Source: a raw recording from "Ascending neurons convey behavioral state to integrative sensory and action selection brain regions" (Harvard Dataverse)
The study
A screen of ascending neurons, which project from the ventral nerve cord to the brain of adult Drosophila. Axons were imaged by two-photon microscopy in cross-section in the neck connective while tethered flies behaved on a ball, spontaneously or after CO2 puffs.

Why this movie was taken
One of 50 driver lines, each labelling different neurons, filmed to compare axon activity with behavior. Top: side camera, adult female facing right. Bottom: simultaneous two-photon image; cyan = OpGCaMP6f (calcium), red = tdTomato (activity-independent), whitish where both are bright. White outlines and magenta numbers are burned-in ROI marks and can hide part of an axon. About 0.20 µm/pixel horizontally; vertical scale and camera scale unknown. 0-9.97 s at 30 frames/s, but the two-photon image updates only about 4.3 times/s. CO2 puff from a needle in front of the fly at 9.0-9.5 s (±0.2 s). Compressed, shrunken rendering, not dF/F; speckle is noise and can mask small changes; black margins are probably padding or motion correction. The window (seconds 6-16 of 150 s) was picked automatically from fluorescence traces.

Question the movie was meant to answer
Does calcium signal in the outlined axons change, and is any change related to the fly's behavior or the puff?

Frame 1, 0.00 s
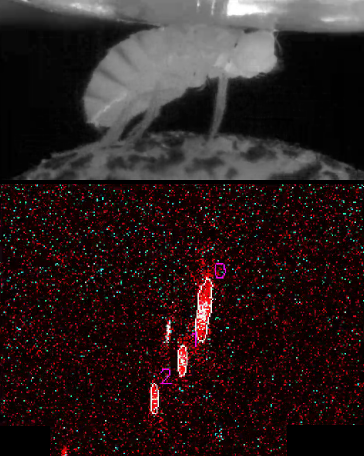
Ascending neurons have their cell bodies in the ventral nerve cord, the fly's leg and wing control centre, and send axons through the neck connective to the brain. In other work, many of them report what the body is doing, such as walking, resting or grooming, so that the brain can interpret sensation and choose actions in context. Here the optical section cuts across axons labelled by SS29633. When an axon fires, calcium enters through voltage-gated channels and brightens OpGCaMP6f over tens to hundreds of milliseconds, followed by a slower decay. tdTomato ignores activity, so it marks where each axon lies and exposes movement or focus shifts that could mimic a response. The CO2 puff near the end adds a stimulus, testing whether these axons follow behavior, the puff or neither.

At the start the fly stands with its visible legs on the ball, though one frame cannot show whether it is still. All three outlined axon profiles carry strong tdTomato. OpGCaMP6f overlaps it most clearly in the middle of axon 0, less in axon 1 and hardly in axon 2, while a thin unoutlined process nearby also carries both. These differences may reflect resting calcium, indicator expression or ongoing firing; only change over time can separate them.

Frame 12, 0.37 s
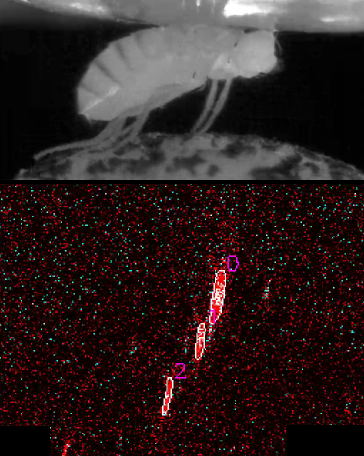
The fly is moving its legs and abdomen and already turning the ball, so its ventral nerve cord is driving propulsion as well as posture. The ball rolls briefly toward the front until about 0.13 s, stays nearly still, then rolls quickly toward the rear from about 0.27 s, by roughly a tenth of its visible width before 0.37 s. A hind leg lifts and extends behind the abdomen at about 0.20 s and returns to the ball just before that rearward roll, a second front leg comes into view beside the first, and the abdomen lifts and extends rearward. Stance legs are therefore probably pushing the fly forward, though one short push does not establish a walking bout.

The three axons shift together and tilt while their profiles change length, probably because body movement pulls on the neck connective and carries tissue through the optical section. The thin process beside axon 0 loses both OpGCaMP6f and tdTomato, which fits leaving the focal plane better than falling calcium. Inside the outlined axons, OpGCaMP6f overlap varies but shows no clear rise independent of tdTomato. This push therefore has no evident calcium response yet, though a small one could be hidden by the motion and noise.

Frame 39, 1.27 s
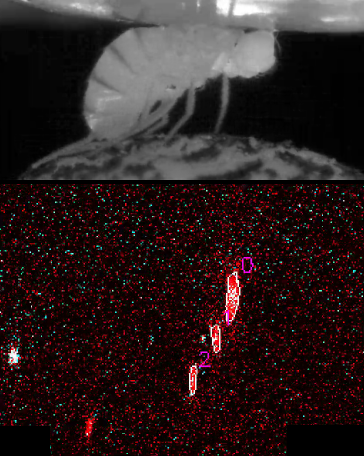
The fly's motor system now changes posture while still driving the ball. The rearward roll begun before 0.4 s ends by about 0.47 s, reverses slightly, and gives way to a slow rearward drift from about 0.63 s. A hind leg extends behind the body again at about 0.53 s and returns; from about 0.8 s the abdomen flexes down until its tip is near the ball, while the visible front legs spread apart. Ventral nerve cord circuits are probably coordinating leg and abdominal muscles, with planted legs pushing the ball slowly rather than only adjusting posture.

The neck connective moves with this change. Axons 1 and 2 shorten in cross-section, all three profiles draw closer together, and a tdTomato-labelled process below them comes further into view. A process with both OpGCaMP6f and tdTomato appears far to one side by 1.13 s, more simply explained by tissue entering the imaged section than by firing. The thin process beside axon 0 returns at 0.67-0.80 s and fades again, which fits the earlier focal-plane explanation. Axon 0 keeps its OpGCaMP6f overlap, but no outlined axon shows a clear, lasting rise with this movement.

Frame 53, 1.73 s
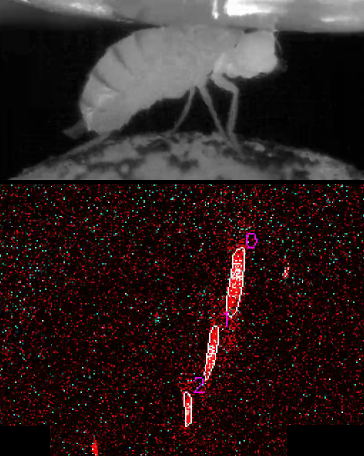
The fly's leg circuits now produce something close to a step. A front leg swings forward through the air at 1.43 s, lands ahead of the head by 1.50 s and is drawn back under the body by 1.73 s, while the ball's surface pattern shifts. This swing followed by stance favors walking or pulling on the ball over mere postural adjustment. The abdomen then extends from its curled posture as a hind leg projects behind it.

The connective deforms again: axon 0 tilts by 1.33 s, then by 1.57 s it straightens, axons 0 and 1 lengthen and all three spread apart. The distant double-labelled process has gone, and another appears briefly below axon 2, supporting tissue motion through the section. OpGCaMP6f overlap spans more of axon 0, but so does tdTomato, so a larger profile explains it without added firing. With only two fresh axon images, a brief response to this step could be missed.

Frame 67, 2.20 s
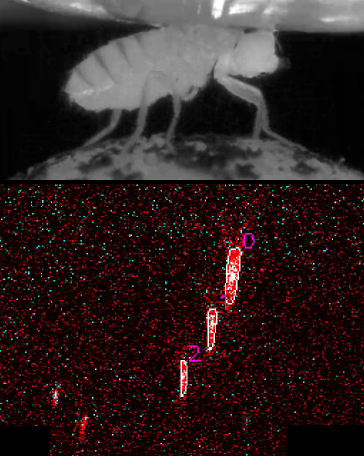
The fly's leg circuits now raise both visible front legs together, which argues against simple alternating walking, yet the ball keeps rolling rearward beneath the fly. At 1.80-1.90 s both front legs reach forward off the ball, so middle and hind legs are probably supplying the push; one front leg is back down by 1.97 s while the other stays raised through 2.03 s, when a hind leg also extends behind the body. By 2.13 s the front legs are down and the abdomen has risen from its curl to nearly level, and the ball goes on turning rearward through 2.20 s, so the fly is driving forward rather than holding a stance. Neither front leg visibly rubs the head or the other leg, so grooming has little support.

As the legs lift, axons 0 and 1 shorten and the three draw together again. Thin processes beside axons 0 and 1 appear by 1.80 s and are gone by 2.03 s, as expected if tissue crosses the section. OpGCaMP6f overlap looks denser in the middle of axon 0, possibly a small calcium rise, but the changed profile and strong tdTomato leave that unproven.

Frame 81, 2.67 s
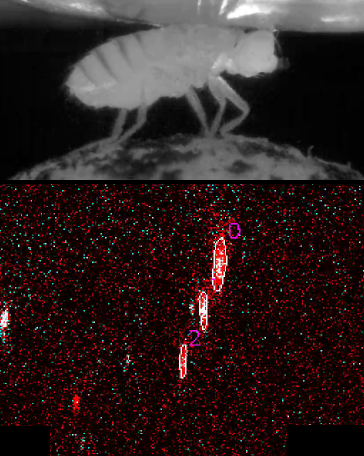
The fly's leg circuits now produce coordinated forward walking, clearer than the single step seen earlier. The planted front legs are drawn back under the body between 2.20 and 2.60 s while a middle leg swings forward by 2.27 s, followed by the other by about 2.50-2.60 s. The hind legs trail behind, then come forward by 2.67 s. A bump on the ball travels toward the fly, as expected if stance legs push the surface rearward.

Only two fresh axon images cover this bout. Axon 0 broadens and axons 1 and 2 shorten by 2.27 s; by 2.50 s axon 0 narrows and all three shift. Axon 0's dense central OpGCaMP6f overlap does not persist, so the possible rise at 2.20 s gains no support. Axon 1 gains whiter overlap by 2.50 s, perhaps a calcium rise with walking, but its profile lengthens and double-labelled processes also appear beside it and at the far edge, so tissue shift remains a strong alternative.

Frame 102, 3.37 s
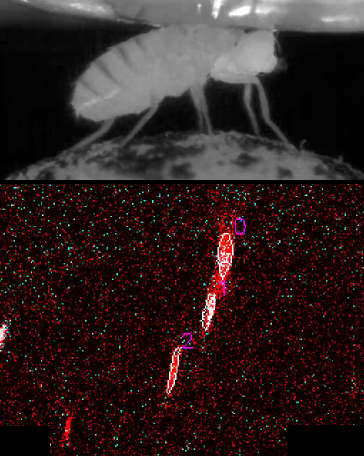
The fly's leg circuits finish the forward reach and then hold a stance. The front legs are folded under the body until 2.80 s; as they reach out the ball rolls briefly back toward the front, and it stops at about 2.9 s. At 2.90 s one front leg reaches ahead in the air while the other is already forward on the ball. Both are planted ahead of the head by 3.13 s, with the hind legs braced behind and the rear of the abdomen lower. Posture then barely changes through 3.37 s, so walking has at least paused.

This pause helps test axon 1's possible walking response. Its OpGCaMP6f overlap is weaker by 2.80 s, when its profile shortens, but dense again in the next two images, from about 2.93 s, with the fly standing: about 40% above its average before 2.4 s. Calcium tied to stepping should have fallen instead. The double-labelled process at the far edge is still absent at 2.93 s and returns only in the later image, so its entry into the section does not by itself account for axon 1's recovery. A modest calcium rise as the fly comes to rest is possible, though other tissue shifts are not excluded. Axon 0 lengthens, then shortens, without a clear independent OpGCaMP6f change, and axon 2 lengthens but stays mostly tdTomato.

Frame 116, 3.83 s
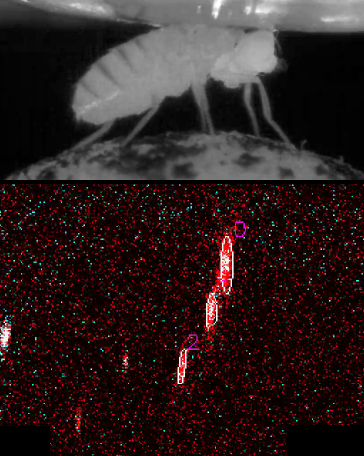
The fly's leg circuits now maintain a stance: all visible feet stay planted and the ball hardly turns, although the middle legs draw slightly closer together and the abdomen tip sinks a little. At 3.83 s the mouthparts bulge below the head, probably the start of proboscis extension, with the legs still in place.

The connective keeps shifting during this pause. By 3.43 s axon 0 tilts and axon 2 shortens; by 3.67 s axon 0 is upright and longer, while a small double-labelled process appears beyond axon 2. Visible stepping is therefore not required for tissue displacement; internal movements, such as those of the gut or neck muscles, might contribute.

Axon 1 keeps the higher OpGCaMP6f overlap it reached as the fly came to rest, about a third above its level in the first two seconds, although its profile changes shape. That persistence fits a modest, maintained calcium level better than a single step-locked pulse, but a slow drift of the section could look the same. Axon 0 changes too little to separate from noise, and axon 2 remains mostly tdTomato. The axon image predates the mouthpart movement, so it cannot show a response to it.

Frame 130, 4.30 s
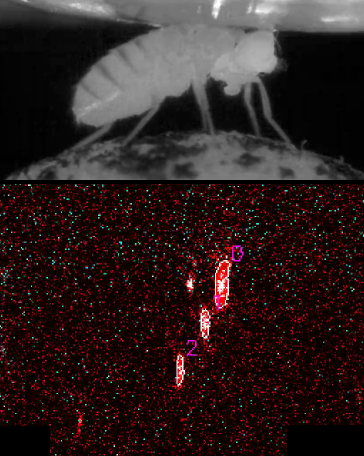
The fly's feeding motor circuits now extend the proboscis, confirming the movement suspected at 3.83 s. The mouthparts swing down and project below the head by about 3.90-4.00 s, then stay out through 4.30 s while every visible foot remains planted. Proboscis motor neurons lie in the brain's gnathal ganglia, so this action can occur without leg movement. In other work, some ascending neurons are active during proboscis extension.

The connective shifts as the mouthparts move, perhaps because head muscles and the foregut pull on it. At 3.90 s OpGCaMP6f overlap spreads along axon 0 and thins in axon 1; by 4.13 s it is concentrated in axon 0's middle and dense in a shortened axon 1. Axon 2 gains slight overlap. A double-labelled process beside axon 0 appears just as the far-edge process vanishes, so changed sectioning explains much of this. A calcium response to proboscis extension remains possible, particularly in axon 1, but two fresh axon images cannot establish it.

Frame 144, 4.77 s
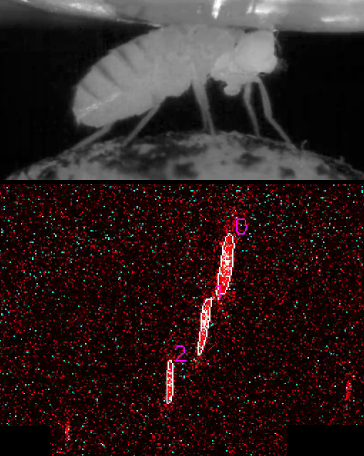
The fly's proboscis motor neurons probably keep firing to hold the mouthparts out, since the proboscis stays below the head throughout with no visible retraction. The leg circuits hold the stance, with every visible foot planted and the ball still.

This steady posture tests whether any axon tracks held extension. Axon 1 keeps dense OpGCaMP6f overlap at 4.37 s, but by 4.60 s the overlap is patchier and the profile longer. A signal sustained for the whole extension is therefore not supported, although a brief response at its onset could be decaying. Axon 0 lengthens, then narrows, with scattered overlap in both states, and axon 2 lengthens but remains largely tdTomato.

The connective still moves without visible body movement: the double-labelled process beside axon 0 elongates, then loses both markers by 4.60 s, as a faint, mainly tdTomato process appears at the far edge. Changed sectioning thus remains the simpler explanation for axon 1, perhaps driven by swallowing or other hidden internal movement.

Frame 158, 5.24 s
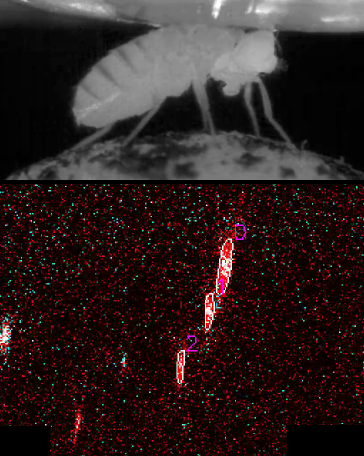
The fly's motor system maintains the same state: the proboscis stays out, every visible foot remains planted and the ball is still. Proboscis motor neurons are probably firing steadily, so axon changes here cannot be attributed to a new visible action.

The connective nevertheless moves. By 4.83 s axons 1 and 2 shorten sharply and axon 0 straightens, while a bright double-labelled process enters at the edge opposite the faint one seen earlier, along with a small process richer in OpGCaMP6f than tdTomato. Their joint arrival fits tissue entering the section; the small process may simply express more indicator.

At 4.83 s OpGCaMP6f overlap is higher in all three axons than at 4.60 s, including axon 2. By 5.07 s axon 2 has fallen back, while axons 0 and 1 stay near their new levels. A change shared by all three just as new processes enter suggests altered sectioning, although a common calcium rise is also possible. Axon 1's recovery during held extension weakens the idea of a single decaying response to its onset.

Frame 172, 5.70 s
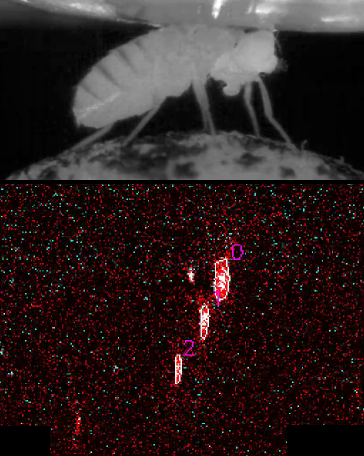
The fly's motor system is still holding the same state, with the proboscis out, every visible foot planted and the ball still, so there is again no new action for the axons to report.

The connective keeps moving. Axon 0 broadens by 5.30 s and becomes short and upright by 5.54 s, when the double-labelled process beside it returns and the bright edge process disappears. A similar exchange occurred near 4.13 s, so the tissue may be shifting back and forth between positions, perhaps with swallowing or other internal muscle activity.

Axon 1 keeps dense OpGCaMP6f overlap through both updates while its neighbours change. Axon 0 is now about a quarter brighter than in the first seconds of the movie, even though its profile is short, and axon 2 brightens again by 5.54 s to well above its early level. A modest calcium elevation across the three axons therefore becomes more plausible, though without a matching new action, and shifting tissue still competes. The small OpGCaMP6f-rich process gives way to a mainly tdTomato one in nearly the same place, so my earlier suggestion of higher indicator expression is now doubtful.

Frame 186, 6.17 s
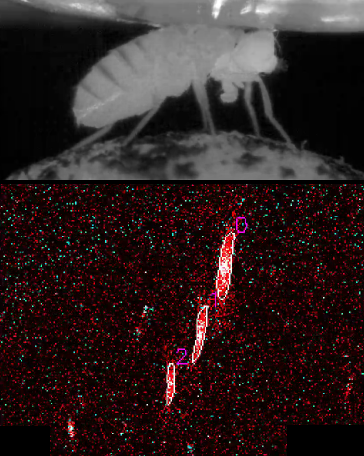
The fly's proboscis motor neurons now drive a further extension. The mouthparts hold their earlier position through 5.94 s, begin to drop near 6.00 s and hang clearly lower by 6.17 s, while every visible foot stays planted. The long hold described earlier was therefore only a partial extension, and feeding motor output has stepped up without the legs joining in. In taste-evoked extension the rostrum lifts before the haustellum unfolds (PMC5315463); the two stages here could be those joints, but the side view does not resolve them.

The connective moves before this begins: by 5.77 s axon 0 lengthens greatly and tilts while axon 1 shortens, so visible proboscis motion cannot have caused that shift. By 6.00 s axon 1 lengthens, and the double-labelled process beside axon 0 largely fades. OpGCaMP6f overlap is dense in axon 0's middle in both updates, but its tdTomato profile also enlarges. Axon 1 changes no more than the noise, so its raised level persists, and axon 2 stays above its early level while dipping by 6.00 s. The last axon update falls at the onset of the new extension, so any response to it is still unseen.

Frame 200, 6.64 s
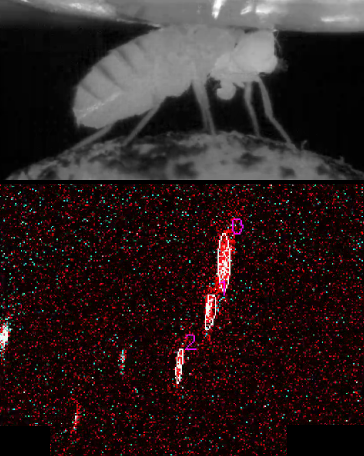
The fly's proboscis motor output now eases: the mouthparts stay low through 6.40 s, then draw up and back slightly by 6.47 s, the tip looking rounder, while every visible foot remains planted. The extension begun near 6.00 s thus partly reverses within about half a second, probably a small pumping or probing movement of an already extended proboscis.

The 6.24 s axon image is the first with the proboscis fully lowered; the one at 6.47 s catches it drawing back. By 6.24 s axon 1 shortens and its OpGCaMP6f overlap becomes denser, a possible response to the extension, but axon 2 lengthens and tilts and the bright double-labelled edge process returns, repeating its appearance with a shortened axon 1 at 4.83 s. That recurrence favors tissue moving back into the same section. At 6.47 s axon 1 is dimmer again, whereas axon 0 brightens and axon 2 reaches nearly double its level in the first three seconds, with a small OpGCaMP6f-rich process beside it. The axons thus do not peak together. Axon 2's gain extends the slow increase seen since proboscis extension began, which makes calcium a more serious candidate, although it also shortened at this update.

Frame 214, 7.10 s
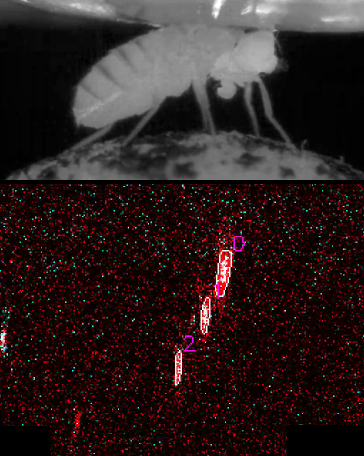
The fly's motor system settles back into a hold. The proboscis stays out at its partly raised position, every visible foot is planted and the ball is still, so proboscis motor neurons are probably firing steadily again after the brief deeper extension.

This makes the interval a test for activity trailing that extension. Axon 1 keeps dense OpGCaMP6f overlap at both updates, 6.70 and 6.94 s, even as its profile first nearly meets axon 0 and then separates. Axon 2 holds its gain at both, well over half above its early level, with no decay beyond noise. Axon 0 dips as it tilts and then brightens as it shortens, so its change follows its shape.

The connective is still moving: a faint double-labelled process beyond axon 0 is present only at 6.70 s, the small process beside axon 2 fades and vanishes, and the bright edge process shrinks. Axon 2 stays bright through these exchanges, so no single one of them explains its gain. A maintained calcium level during stance and proboscis extension fits, but a slow drift of the imaged section remains possible, and no axon shows a discrete after-response to the deeper extension.

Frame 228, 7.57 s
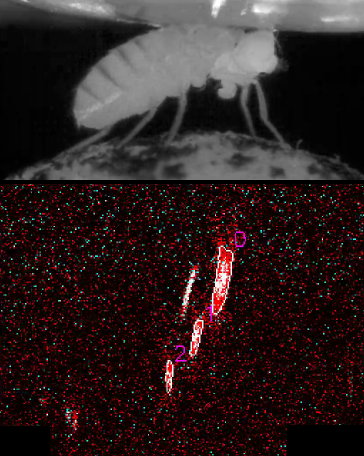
The fly's leg circuits end the long stance while proboscis motor output holds the mouthparts out. Between 7.40 and 7.50 s a middle leg's foot moves well rearward on the ball, the ball itself begins to turn rearward, and by 7.57 s the front feet have been drawn slightly back. The middle foot travels several times farther than the ball surface, so it must have been repositioned or slipped, while the legs still planted on the ball begin to push; whether stepping resumes is not yet clear.

The connective shifts before any visible leg movement. At 7.17 s axon 1 shortens as the far-edge process disappears and the double-labelled process beside axon 0 returns; by 7.40 s that process elongates, axon 0 lengthens and axon 1 tilts and lengthens. OpGCaMP6f overlap fills more of axon 0's middle, which could reflect firing ahead of the movement, but tdTomato enlarges too and the same exchange has occurred during stillness. Axon 2 remains about half again as bright as in the opening seconds and axon 1 stays dense. Any calcium response to the leg movement itself is still unseen, because the last axon image precedes it.

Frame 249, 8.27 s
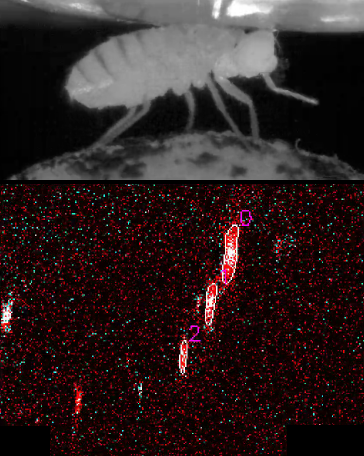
The fly's leg circuits restart forward movement as feeding motor output ends. The proboscis folds away within about 0.1 s, still out at 7.57 s and gone by 7.63 s, just as the front legs are pulled back and the ball's rearward roll gathers speed. The front legs are bent under the body by 7.80 s and the abdomen rises by 7.94 s. At about 8.13-8.27 s a front leg swings out level with the head and reaches down ahead, a middle leg comes forward, and the ball briefly rolls back toward the front, so this bout includes a short reversal of drive. Both changes precede the puff, so neither is a response to CO2.

This change of behavior is not matched by an abrupt change in the axons. Axon 0's OpGCaMP6f is essentially constant at 7.67, 7.94 and 8.14 s, and axon 2 stays above its early level even though the proboscis has withdrawn, so its elevation does not track extension itself. Axon 1 is lower at 7.67 s and recovers gradually by 8.14 s, a possible modest rise with walking. However, the process beside axon 0 disappears, a bright edge process enters and another appears beside axon 1, so tissue shift still competes.

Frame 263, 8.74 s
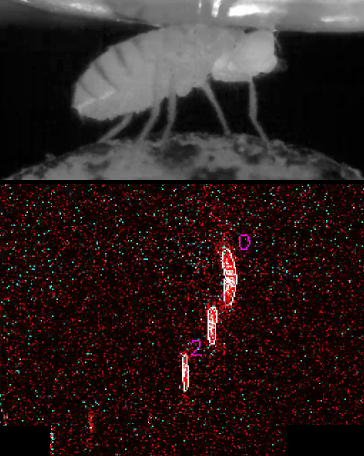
The fly's leg circuits sustain the walking bout begun before the puff and now drive the ball harder. The reaching front leg lands ahead of the head by about 8.44 s, a hind leg bends and swings beside the abdomen at 8.44-8.50 s, and both front legs are planted forward by 8.57 s. From about 8.47 s the ball turns rearward in the fastest sustained roll so far. By 8.74 s hind and middle legs have regrouped under the body while the abdomen has sunk, consistent with several legs stepping and pushing in turn.

Two fresh axon images test the possible walking response. At 8.34 s OpGCaMP6f overlap is dense along axon 0's middle, but its tdTomato profile broadens; by 8.57 s axon 0 bows and narrows and is slightly dimmer. Axon 1 does not fall as stepping continues and axon 2 keeps its raised level. Fast forward drive therefore neither adds an obvious calcium response nor abolishes the elevation carried over from the stance, so locomotor speed alone does not set it. The processes beside axon 1 and at the edge fade together, again pointing to tissue displacement.

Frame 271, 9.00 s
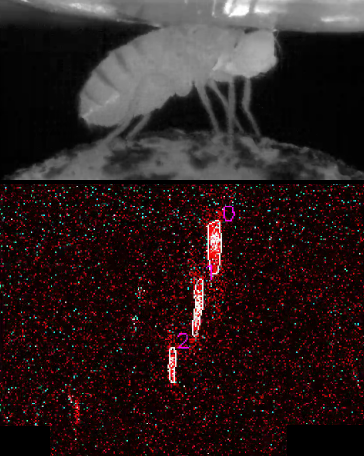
The fly's leg circuits continue walking up to the expected start of the puff, with faster stepping than earlier in the bout. The planted front legs are drawn back by 8.84 s, one swings through the air ahead of the head at 8.87 s and is down by 8.90 s. The ball turns steadily rearward until about 8.97 s, then starts to roll the opposite way at 9.00 s, when four legs stand bunched under the thorax and head and two are braced behind. Because puff timing is uncertain by 0.2 s, this reversal could be a first reaction to arriving CO2 or airflow, but the walking began well before it and a similar reversal occurred near 8.2 s.

OpGCaMP6f in axon 1 reaches its highest level so far at 8.77 s, and axons 0 and 2 are also bright, reviving the possibility of brief calcium rises during stepping. However, axons 0 and 1 shorten and the double-labelled process beside axon 0 returns. At 9.00 s that process is gone and axon 0 is dimmer, while axon 1 lengthens yet stays well above its early level and axon 2 holds its gain. Tissue shift still competes, so these images give a moving baseline for the puff.

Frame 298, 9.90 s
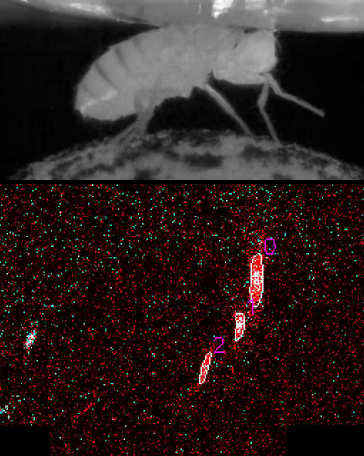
The fly's leg circuits break off steady forward drive at the expected onset of the CO2 puff. The ball, already reversing at 9.00 s, jerks sharply toward the front by 9.03 s as a front leg reaches ahead and the abdomen drops, then only rocks back and forth with weak net rearward motion, about a fifth of its speed just before, until about 9.7 s. The legs keep moving: the front legs land ahead of the head by 9.14 s, both are off the ball at 9.30 s and planted again by 9.47 s. Fast rearward rolling returns from about 9.73 s, and one leg reaches forward at 9.90 s. This looks like a brief startle or backward push followed by slowed walking, but reversals near 2.8 and 8.2 s occurred without a puff and there is only one trial.

Axon 2's OpGCaMP6f is still raised at 9.30 s, then falls by 9.47 s to near its opening level and stays low at 9.74 s. Axons 0 and 1 show no comparable drop. The fall follows the puff, but all three axons also shift markedly to one side at that moment and a double-labelled process enters at the far edge by 9.74 s, so tissue displacement could produce it. No outlined axon shows a clear rise to the puff.

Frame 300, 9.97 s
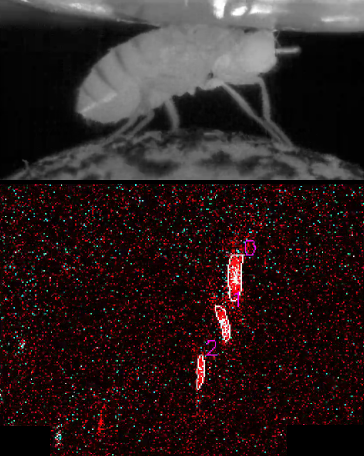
The fly's leg circuits are still generating steps about half a second after the expected puff, and forward drive is strong again. The reaching front leg lands ahead of the head by 9.94 s as a middle leg comes forward beneath the body and the ball turns rapidly rearward. At 9.97 s a slender segment projects in front of the head while only one front leg remains visible below it, so the other has probably lifted into a high swing, as it did during walking before the puff.

The single fresh axon image, at 9.94 s, shows axon 0 shorter and broader with OpGCaMP6f overlap still in its middle, axon 1 longer and tilted with overlap mainly toward one end, and axon 2 mostly tdTomato, back at the low level of the opening seconds. The far-edge double-labelled process fades as another enters near the opposite border of the section, so tissue displacement could still contribute. The excerpt thus ends with axon 2's slow elevation over, but without a calcium change that starts and stops with walking, proboscis extension or CO2; traces from unsaturated images, corrected with tdTomato, would be needed to confirm the slow change.

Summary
Leg and abdominal motor circuits in the ventral nerve cord, and proboscis motor neurons in the brain, drive the fly's behavior. SS29633 axons run through the neck between these centres, and their OpGCaMP6f should brighten when they fire. The fly first pushed the ball and flexed its abdomen (0-1.3 s), made a step-like swing (1.4-1.7 s), lifted both visible front legs while the ball kept turning (1.8-1.9 s) and walked forward (2.2-2.7 s). The ball stopped near 2.9 s. The proboscis extended at 3.8-4.0 s, dropped further at 6.0-6.4 s and partly withdrew. The ball moved again from 7.4 s, and the proboscis folded away at 7.57-7.63 s as the front legs pulled back. Walking was fast from about 8.5 s, but at the expected puff the ball jerked backward (8.97-9.03 s), forward drive fell to about a fifth, and fast walking returned from about 9.7 s. Throughout, the axon profiles shifted and changed length, even during stillness. OpGCaMP6f rose slowly in all three axons, most in axon 2.

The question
This movie answers the question only partly. OpGCaMP6f does change: axon 1 is about a third brighter on average from 2.5 s on than before, axon 0 about 15-20% brighter at roughly 4.8-8.8 s, and axon 2 about half again as bright from the start of proboscis extension until just after the expected puff, returning to its opening level by 9.5 s. The tdTomato around the axons shows no matching change, but inside them it is close to display saturation, so a slow drift of the section cannot be excluded. No change is locked to an action: axon 2 stays bright after the proboscis folds and during fast walking, and axon 1 stays bright through stance and walking. A slow response to rest or proboscis extension is therefore possible; large, brisk responses such as the roughly twofold rise visible in line SS42749 are absent. Behavior did change at the puff, with a possible drop in axon 2, but this is one trial and coincides with tissue displacement.

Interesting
1. Proboscis extension began during stance and ended within about 0.1 s as the front legs began pulling back (3.8-7.6 s). Feeding and locomotor circuits may suppress each other. Confidence in the sequence is high, in suppression low, from one episode. Many bouts, with proboscis motor neurons activated or silenced during walking, would test it.

2. The connective moved while the visible legs and proboscis were nearly still (4.4-5.9 s), with double-labelled processes entering and leaving the section. The nerve cord is known to move and deform during behavior (PMC6197219); here swallowing, gut or neck muscle movement might pull on it. Displacement is fairly certain, its cause a guess. Fast volumetric tdTomato imaging with foregut or neck muscle recording would test it.

3. Axon 2 began with the weakest OpGCaMP6f and showed the largest relative rise, then fell soon after the puff. Its neuron may respond slowly to rest or feeding posture and be suppressed by CO2 or startle, or the section may have drifted. The brightness change is moderately certain, its meaning unknown. Averaging tdTomato-corrected traces over many rests, extensions and puffs would separate these.

